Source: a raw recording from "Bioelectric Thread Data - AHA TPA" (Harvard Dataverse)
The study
The authors make fibrin threads seeded with human iPSC-derived cardiomyocytes (WTC-GCaMP6f line), meant to carry excitation between pieces of heart tissue. Here they test delivering them as sutures into an isolated, Langendorff-perfused healthy rat heart.

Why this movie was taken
It is one of repeated, non-independent trials on one heart that received three sutures in turn; this is suture 3 with no stimuli on the trigger channel. Other trials show another side or pacing at 1 or 2 Hz. The left ventricle is viewed. Left panel: raw fluorescence, grey (inferred green camera, gamma 0.7). Right panel: dF/F, 0-10%, square-root scale, black-purple-orange-pale yellow, against a running 4 s resting baseline, lightly smoothed and damped in dim areas. The channel mixes GCaMP6f calcium (human cells only) with a weak rat di-4-ANEPPS voltage signal (1-2%, brightening on depolarisation). 546 frames of 30 ms, each averaged from 1 ms frames, cover the whole recording, 0-16.38 s. About 33 µm per pixel before 3x enlargement. Motion is uncorrected, so flicker at edges and texture may be movement; glow beside tissue may be scattered light. Use of a contraction blocker is not recorded. No structures are labelled.

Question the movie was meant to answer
Without pacing, what fluorescence changes, if any, occur in the sutured heart, where and when?

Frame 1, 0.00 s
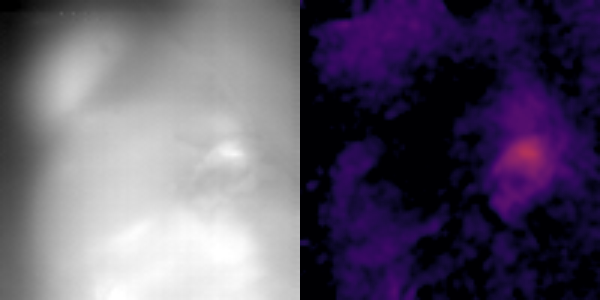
The system is two populations of heart muscle sharing one organ. The rat left ventricle, kept alive by perfusing its coronary arteries, normally beats from its own pacemaker: depolarisation spreads through gap junctions, opens calcium channels and triggers the calcium release that drives contraction. Stitched into it is a fibrin thread carrying human iPSC-derived cardiomyocytes, which can beat spontaneously and whose GCaMP6f brightens as cytosolic calcium rises. Without pacing, the recording asks whether either population is active, and whether their timing looks linked or independent. Matched timing alone would not prove electrical coupling, since the beating wall also moves the thread.

At the outset, fluorescence is already raised above rest in one compact focus of about 2%, lying on the bright, irregular patch in the wall that is probably the suture or its entry site. Size alone does not separate this from the 1-2% expected of the rat voltage dye, but its confinement to the patch does. Human cells with raised calcium are a possible source; shifting of such a bright, textured object, or a local fluorescence decline seen against a moving baseline, could do the same. Fainter patches, about 0.5% or less, lie over the ventricle and the tissue above it, fitting either rat depolarisation or motion. One frame cannot show whether any of these signals is rising or falling.

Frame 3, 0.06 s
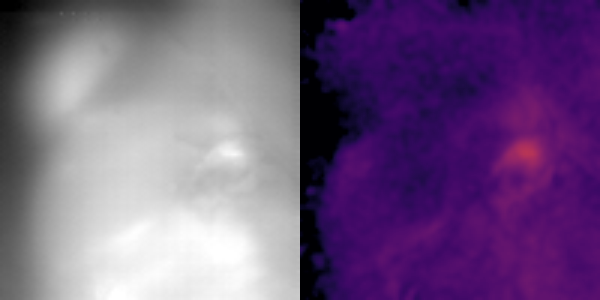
The rat ventricle appears to be depolarising: within 60 ms the wall goes from near rest to about 0.4-0.5% above it, and to nearly 1% low on the suture side. The small size and near-simultaneity fit di-4-ANEPPS reporting an intrinsic beat. The lower ventricle seems to lift a frame before the upper wall, but in rat ventricle excitation usually crosses a few millimetres in about 10 ms, less than one 30 ms frame, so no wavefront or direction can be read from it. The raw view shows no obvious displacement, although small movements could still contribute.

The suture focus behaves differently, holding at about 2.3%. It was already raised before this upstroke, so this beat did not trigger its signal; the wall's lift merely adds a little to it. Human cells with calcium still elevated from earlier would explain that. A displaced bright thread remains possible.

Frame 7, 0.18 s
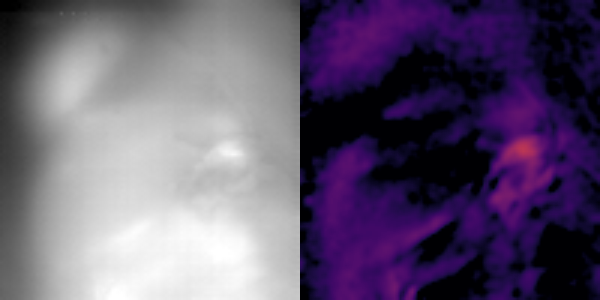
The rat ventricle repolarises, and the tissue then moves. The diffuse lift collapses across most of the wall within about 30 ms, much of it reaching rest by 0.12 s. Such brevity suits the short action potential of rat ventricle and supports reading the earlier lift as an intrinsic beat.

From 0.12 to 0.18 s a different pattern builds: the ventricular margin, the tissue above and narrow streaks along the lower wall strengthen to about 0.5-0.7%, beside sharply bounded areas at or below rest. Membrane voltage should not split neighbouring muscle this way, so textured tissue is probably shifting by a small fraction of its own texture. Contraction lagging excitation is one source of such a shift; perfusion pulses or another chamber are others.

The suture focus stays near 2.4% while the rat signal falls, with no clear decline. It therefore outlasts this action potential, as raised human-cell calcium could, but streaks forming just below it suggest that motion contributes there too.

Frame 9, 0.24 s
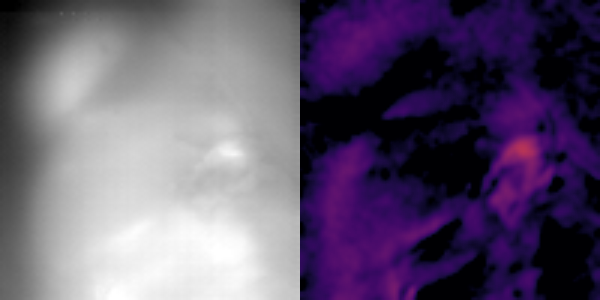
The rat ventricle stays electrically quiet: no second wall-wide lift follows the upstroke near 0.06 s. A gap of about 180 ms is unremarkable, since isolated rat hearts commonly beat every 200-300 ms.

The mechanical reading from 0.18 s now looks less secure. The raised margin, upper tissue and lower streaks keep nearly the same shape and strength, with only small changes at their edges. A rat twitch would normally be developing or relaxing over 60 ms, so the wall may instead be resting in a slightly different position from its baseline, or the fluorescence may be drifting slowly. A held contraction is possible but less natural.

The suture focus also stays near 2.3%, without the decay expected eventually from a human calcium transient. Slow iPSC-cardiomyocyte calcium handling could still explain about 240 ms of elevation, but such flatness, shared with the surrounding texture, makes a positional or baseline offset more plausible. A later fall at the focus alone would favour calcium or faster local bleaching.

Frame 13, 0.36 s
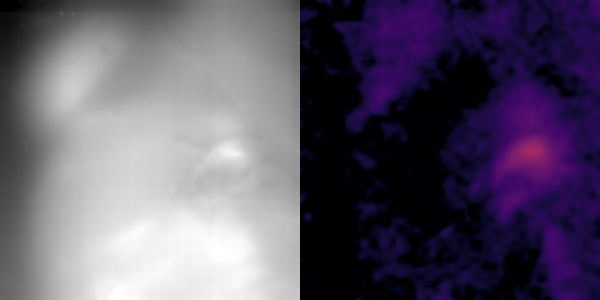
The rat ventricle is probably returning to its earlier position. The raised margin and lower streaks fade only slightly until 0.30 s, drop sharply by 0.33 s and are almost gone at 0.36 s, with the outer margin now at or below rest. Because the pattern followed the upstroke, held, then released together across the wall, a movement lasting about 200 ms now looks likelier than a fixed offset or slow drift. Twitch and relaxation, with calcium reuptake ending it, would fit, though this channel does not report rat calcium and one cycle cannot exclude a tug from another source. No new wall-wide depolarisation follows, so about 300 ms have passed since the last.

The suture focus dims modestly, from about 2.3% to 1.8%. It loses its sharp internal streaks and becomes a smooth glow with a diffuse halo. Motion probably made the streaks, while the glow that outlasts them is a real local excess of fluorescence, blurred by tissue scattering: raised human-cell calcium would give it, and so would a patch that is bleaching faster than its surroundings. A residual shift of the thread remains possible, and its eventual decay is still unseen.

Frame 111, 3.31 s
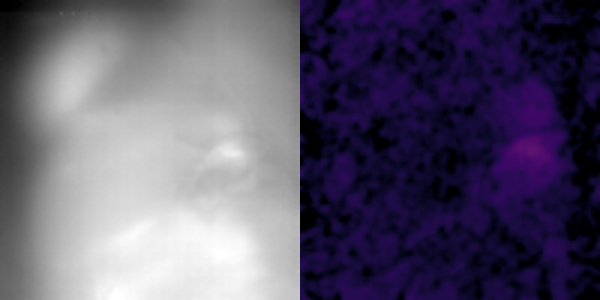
The rat ventricle fires brief, regular action potentials, one about every 0.34 s since the upstroke at 0.06 s, or roughly 175 per minute. The latest, at 3.09-3.12 s, is a smooth lift of 0.3-0.4%, reaching about 0.6% low on the suture side, and it is largely gone by 3.15 s. This steady repetition strengthens the reading of intrinsic beats reported by the voltage dye.

Movement does not keep step. In the first 1.6 s the tissue swings about every 0.4 s, falling further behind each upstroke; later a faint marginal band and lower streak appear at 3.01-3.07 s, before the upstroke, and weaken after it. A ventricular twitch should follow excitation at a fixed delay, so another source, such as the atria or the perfusion, probably contributes.

The suture focus has fallen smoothly from about 2% to 0.7% and shows no clear rise after any beat, so there is no evidence that rat excitation triggers a human calcium transient. Its fluorescence falls nearly twice as fast as that of neighbouring muscle. Slowly falling calcium would fit, but so would faster local bleaching, or thread settling, against the running baseline.

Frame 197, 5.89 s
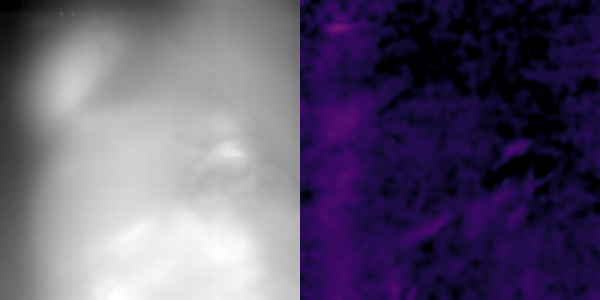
The rat ventricle is beating at its own rhythm: two brief, wall-wide lifts, near 5.49 and 5.83 s, are about 340 ms apart, or roughly 175 beats per minute, as in the earlier beats. The first reaches about 0.5% over the wall, the second nearly 0.4%, and both about 1% low on the suture side; the second has collapsed by 5.89 s. The difference is probably only how each beat fell across the 30 ms frames.

Movement now recurs about once per beat. Some 60 ms after each lift the margin, lower streak and suture edge form nearly the same pattern; before the next lift, much of the lower wall drops below rest while a band beside the upper tissue strengthens. Contraction followed by relaxation and filling would look like this, but the swing reached its extreme at a different phase in the opening seconds, so it is not a simple twitch locked to the upstroke.

The suture focus has lost its smooth glow and by about 5 s is close to baseline. Small streaks around it change within each beat, and a dark pit stays there during the second lift. Human cells therefore show no detectable calcium rise following these beats, although motion or the running baseline could hide a weak one.

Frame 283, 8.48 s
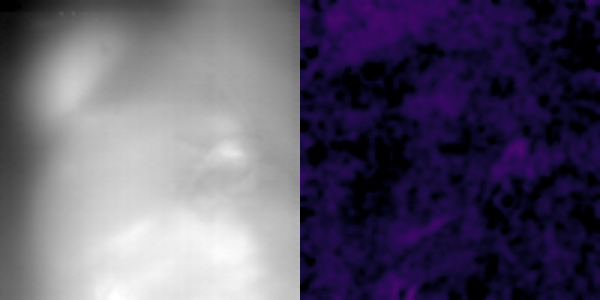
The rat ventricle keeps its rhythm through a shift of the whole preparation. Between about 7.1 and 7.6 s the ventricle, suture and upper tissue move together by roughly 10 µm, then creep back over the next second. The border beside the upper tissue darkens, the upper tissue and lower streak brighten to about 1.1%, and a crescent on the suture rises to about 1.4% beside dark pits. Paired bright and dark edges mark displacement, so this suture rise, fading by about 8.5 s, is probably the bright thread moving rather than human calcium. A position change of the heart or a perfusion disturbance would do this.

The beats run straight through it: the upstroke at 8.22 s comes seven 340 ms cycles after the one at 5.83 s. It lifts the wall by about 0.6%, again most strongly low on the suture side, and is gone by 8.28 s.

The margin, lower streak and upper-tissue pattern is already strong 30-70 ms before that upstroke, partly as a remnant of the shift, and weakens as the left-hand wall falls below rest at 8.36-8.42 s. Contraction may cause the later fall.

The suture focus returns to about 0.4% by 8.48 s, with no distinct calcium rise in the 240 ms after the beat.

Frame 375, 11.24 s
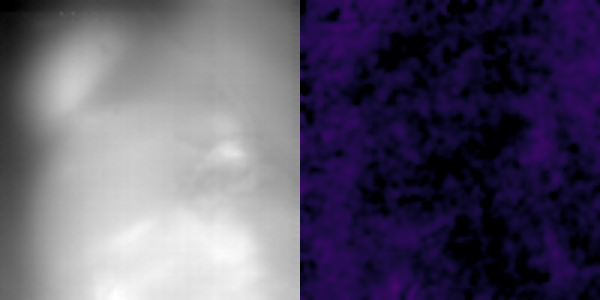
The rat ventricle keeps its intrinsic rhythm: one brief wall-wide lift at 10.95 s, about 0.5% and up to 1.2% low on the suture side, is largely gone by 11.01 s and comes eight 340 ms cycles after the beat at 8.22 s.

The movement order is clearer in this cycle. The left-hand wall falls below rest 30-90 ms after the upstroke, fitting contraction, while the margin and lower streak return at 11.15-11.18 s and fade just before the next beat is due, fitting relaxation and filling. From about 9 to 11 s the swing stays near this timing, though earlier it lay almost half a cycle away, so the ventricle may not be its only driver.

The spot low on the suture side is already raised before the lift and outlasts it, so the stronger signal there is partly moving texture, not just depolarisation.

At the suture, dark pits beside a brighter patch suggest a bright thread being displaced; this patch stays near 0.6% or below. From about 11.1 s the smooth tissue just above it begins to brighten relative to its neighbours, by some 0.3% at 11.24 s. That onset comes without an upstroke and is too small yet to call calcium.

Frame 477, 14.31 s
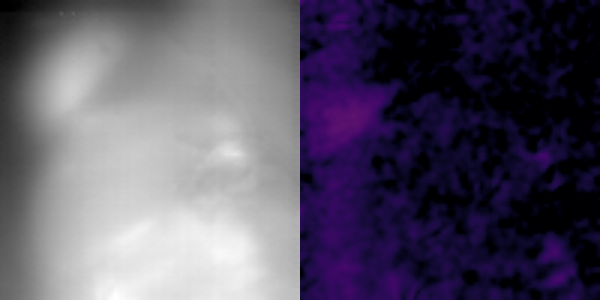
The tissue at the suture brightens by itself while the rat ventricle beats on. Between about 11.1 and 11.4 s a smooth oval, roughly 0.7 mm long and reaching above the bright patch, rises 0.6-0.8% relative to its neighbours. It has none of the paired bright and dark edges of displacement and no whole-heart shift accompanies it, so it is the best candidate here for raised calcium in human cells, seen through scattering tissue. It starts before the upstroke at about 11.3 s, so that beat did not trigger it. It then holds through the following beats with only a slight fall; its fading from view by about 13 s is mainly the running baseline catching up. That is a sustained step, not a beating cell's transient, so a change of depth or focus remains possible.

The rat's own beats continue every 340 ms. The lift at 14.04 s, about 0.5%, is gone by 14.10 s, nine cycles after that at 10.95 s. The lower left wall then falls below rest and recovers by 14.19 s, fitting contraction.

At the border with the upper tissue, probably an atrial appendage, a streak builds before the upstroke and broadens to about 0.8% by 14.31 s. It outlives an action potential, so shifted tissue or slow drift is likelier. Pits at the suture again mark displacement.

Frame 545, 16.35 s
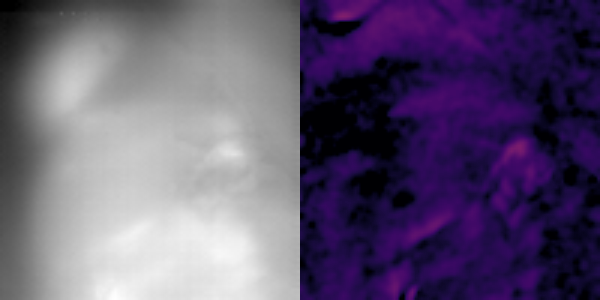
The rat ventricle ends the recording still beating intrinsically: one brief, wall-wide depolarisation of about 0.5% peaks near 16.11 s and is mostly gone by 16.17 s, six cycles of about 340 ms after the 14.04 s beat, so the rate has not visibly changed.

The preparation has meanwhile shifted as a whole. From about 15.1 to 15.6 s ventricle, suture and upper tissue move by roughly 10 µm: the border patch seen at 14.31 s vanishes, the upper tissue and lower streak brighten to about 1.1%, and the low suture side dims. The pattern nearly matches the shift that began near 7.1 s, about 8 s earlier, which suggests a recurring positional or perfusion disturbance. The margin, lower streak and suture streaks then wax and wane at 15.99-16.29 s on top of the new position. The left wall is already below rest at 16.08 s, before the main lift, so its fall cannot be assigned simply to ventricular contraction.

The suture focus rises during this shift to about 1.4% and still shows about 1% at the end, as a crescent with dark pits that changes with movement. Displacement of the bright thread explains it better than calcium. No distinct transient follows the rat beat, so coupling is not demonstrated.

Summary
The rat ventricle runs on its own pacemaker. Brief, nearly simultaneous depolarisations, about 0.5% over most of the wall and about 1% low on the suture side, recur every 0.34 s from 0.06 to 16.11 s, roughly 175 beats per minute, each gone within about 60 ms. No direction of spread can be resolved. Tissue also swings by several micrometres at a similar rate, but its timing wanders against the upstroke, from about 40 ms after it near 0.8 s to about 220 ms near 6 s and close to the upstroke after 9 s. Ventricular contraction alone does not explain that.

The suture focus follows a slower course. It starts about 2% above baseline and falls smoothly to about 0.7% by 3.3 s and near baseline by about 5 s, its fluorescence dropping some 7% against 3% in adjacent muscle. Two later bright crescents there, from about 7.2 and 15.2 s, accompany shifts of the whole preparation and are probably displacement. Between them, at 11.1-11.4 s, a smooth oval over the suture rises 0.6-0.8% above its neighbours without such a shift and stays raised. Rat beats continue unchanged through all of these.

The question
The movie answers partly. Without pacing, the whole rat ventricle depolarises rhythmically, for example at 0.06, 3.10, 8.22 and 16.11 s; this part is clear. The suture changes on its own slow schedule: raised at the start, near baseline by about 5 s, and raised again from 11.3 s. Neither change is a beat-like calcium transient. For comparison, in the 1 Hz paced trial of this heart and suture, compact transients at the suture reach about 25%, last about 0.4 s at half height and follow each stimulus, while the rat wall keeps its own period of about 0.33 s. Nothing of that size or shape occurs here, so the human cells show no clear spontaneous beat and no response to rat beats. Coupling is not demonstrated in either direction. Elsewhere, human grafts injected into rat ventricle fired 1:1 with the host four weeks later, whereas epicardial patches stayed uncoupled (PMC4498815).

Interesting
1. The smooth rise at 11.1-11.4 s begins before an upstroke and then holds, fading from the dF/F view by about 13 s mainly because the 4 s baseline adapts. It could be a sustained calcium rise in human cells, or the suture moving in depth. Moderate-to-low confidence that it is biological. Test with a fixed baseline, a calcium-insensitive reference and a cell-free suture.

2. The opening decline could be calcium falling slowly from an earlier load, or faster bleaching of the suture's fluorophore once illumination begins. Low confidence in either. Test by repeating illumination after a dark interval, and with the cells' calcium held constant.

3. The whole preparation shifts about 10 µm near 7.1-7.6 s and again near 15.1-15.6 s. Sudden shifts about 8 s apart also occur in both unpaced trials of the other side, so a perfusion or bath-level cycle is likelier than the cells. High confidence that these are movement, low in the cause. Test by recording perfusion pressure and bath level.

4. The wandering phase of the faster swing suggests a second rhythm, perhaps atrial beating out of step with the ventricle, or a pump. Low confidence. Test with an atrial electrogram, pump timing and a contraction blocker.

